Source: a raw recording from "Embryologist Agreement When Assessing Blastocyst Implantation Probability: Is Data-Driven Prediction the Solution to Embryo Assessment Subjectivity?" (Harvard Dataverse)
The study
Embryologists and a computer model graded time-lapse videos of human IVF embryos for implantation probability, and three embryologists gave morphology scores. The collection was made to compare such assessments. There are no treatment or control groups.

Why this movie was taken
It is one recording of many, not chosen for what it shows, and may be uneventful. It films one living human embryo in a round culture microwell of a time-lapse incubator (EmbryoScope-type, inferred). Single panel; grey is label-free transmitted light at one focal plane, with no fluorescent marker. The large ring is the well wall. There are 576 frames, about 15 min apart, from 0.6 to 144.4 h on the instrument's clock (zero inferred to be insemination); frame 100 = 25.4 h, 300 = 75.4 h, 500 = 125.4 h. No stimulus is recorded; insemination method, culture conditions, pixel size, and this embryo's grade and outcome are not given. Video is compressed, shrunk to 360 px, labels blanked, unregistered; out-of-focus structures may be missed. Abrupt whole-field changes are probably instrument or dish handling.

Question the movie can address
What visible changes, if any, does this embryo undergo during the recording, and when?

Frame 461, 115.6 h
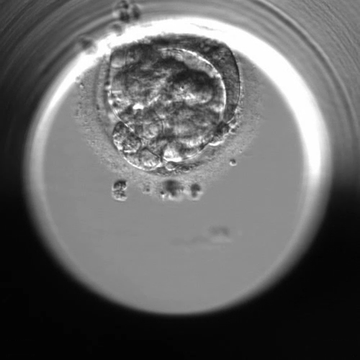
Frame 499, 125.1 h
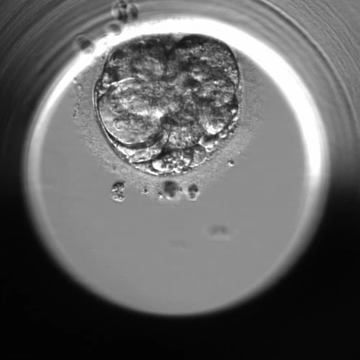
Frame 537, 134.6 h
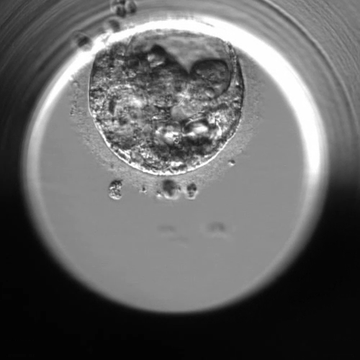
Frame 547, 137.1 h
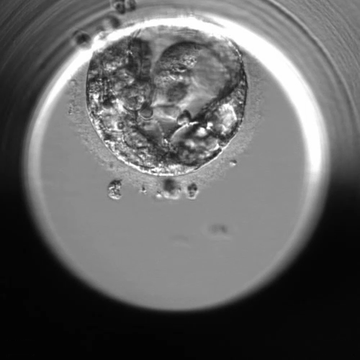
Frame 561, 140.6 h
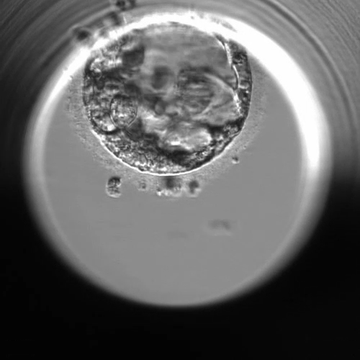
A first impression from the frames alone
Fluid spaces open in different sectors before one cavity persists. The sheets show a curved compartment on the upper fragment-side flank at 115.4-119.4 h, a clear crescent on the opposite flank at 123.4 h, a bright crescent on the lower fragment-side flank at 127.6 h and an upper cavity at 131.6 h. In mouse embryos, microlumens compete and coarsen into one blastocoel. Here much larger pockets may compete over about 15 h, with fluid moving from one to another. This may be a slowed, visible form of lumen selection in an embryo disrupted by excluded material.

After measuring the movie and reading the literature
Early embryo cavities empty, then reopen elsewhere
Before its main cavity settled, one human IVF embryo opened fluid pockets on several sides, emptied two large ones within about 15 to 45 minutes and filled others, probably ordinary early collapse and refilling, though where the fluid went was not measured.

The test that would decide between fluid leaving the embryo and fluid passing between pockets, total fluid volume at each loss, could not be run. There is one focal plane, and the attempted embryo-area mask included the zona and showed no change beyond its noise. What follows is therefore a confirmed observation with an open mechanism.

In this one embryo, clear spaces open in several sectors before one persists. An upper-right space grows from about 113.6 to 119.6 h and is gone one 15-min frame later. The same sector reopens from about 121 h and is seen together with a left crescent at frames 493 and 496. A lower-right space appears at about 125.4 h, reaches a hand-traced 4110 px at 129.1 h, falls to 1580 px half an hour later and is nearly gone by 129.9 h. An upper space follows at about 130.1 h and becomes the final cavity. Zona debris and background do not jump, so focus or handling is unlikely.

The sampled stills suggested a slow contest over 15 h. The full sequence shows gradual filling broken by abrupt emptying. At the two large losses, the two that were examined, the outer edge moves inward on the lower right, clearly at the second and only partly at the first. No matching retraction is clear on the left. Because the movement is local, it fits a leak to the outside and also a pocket emptying into another. After the first loss the same sector refilled, which fits collapse and re-expansion. After the second, another sector filled within about an hour, which leaves internal transfer possible.

Excerpting made the process look smoother than it is, but did not create the pockets. Projection could mislead: spaces that look separate may join outside the focal plane, and an embryo turning out of plane could move a single space. Low frame correlation at the jumps leaves this open.

Several early spaces occur in 3 of 3 other movies, emptying and refilling in 2 of 3, and a clear change of leading sector in 1 of 3. Excluded fragments are not needed to explain several pockets; whether they slow the process is untested.

The readable dataset record does not report this, and the source paper was not reachable. Collapse before full blastocyst formation is already counted in human embryos (PMC11247853), and coarsening of small lumens has a theory based on mouse work (PMC8445475). What remains new is only a sector-by-sector description of one embryo.

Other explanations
(1) Internal transfer between competing pockets. For: D empties at 515-518 and E grows at 519-522, within about an hour; pockets coexist; theory includes coarsening and reversed coarsening (PMC8445475). Against: after A was lost no other pocket is seen at once, and its own sector reopened more than an hour later; volume untested. Likelihood 20%. (2) One connected space crossing the focal plane at different places as inner cells roll or the embryo turns out of plane. For: one plane; frame-to-frame angular correlation drops to 0.45, 0.40, 0.41 and 0.29 at 477, 500, 515 and 517. Against: bottom fragments keep their places across 476-479; angular shift peaks at 0-4 degrees for frames 470-526, but that test was not validated on a known rotation and is weak at the jumps. Likelihood 17%. (3) Focus or handling artefact: zona debris and background do not jump. Likelihood 3%. (4) Excluded fragments slowing or causing the process: no matched comparison was possible; embryos with less excluded material also have several pockets, so they are not needed for that feature. Delay is untested.

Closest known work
Nearest opened: PMC11247853 (passages), time-lapse of 3288 biopsied human blastocysts; 5.6% collapsed only before full blastocyst formation and 3.1% both before and after. Same: early emptying and recovery. Differs: it scores cavity area and outcome; no sector tracking in the passages read. What is left as new: only the description of sector changes in this embryo. PMC8445475 (opened, passages): theory of many microlumens coarsening into one, citing mouse observations; differs in micron-sized lumens and no human time-lapse. PMC8933899 (opened, passages): human blastocoel expansion, mentions collapses; no sector analysis in passages read. Not opened, abstracts only: PMC10546075 and PMC6993169 (spontaneous collapse); PMC9883889 and PMC10772106 (partial or incomplete compaction).

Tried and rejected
Texture mask of embryo area: included zona and debris, so invalid; it showed no shrinkage beyond noise at either loss. Sector texture maps did not isolate cavity from cells, because bright refraction marks fill the cavity. Angular correlation found no large in-plane rotation, but was not validated and is weak at the jumps. Radial edge profiles showed local retraction only, clear at D and partial at A. Hand areas are single tracings. My earlier reading of the retraction as evidence that fluid left the embryo was too strong. Searches for multiple cavities in human blastulation gave no direct match in titles and abstracts.

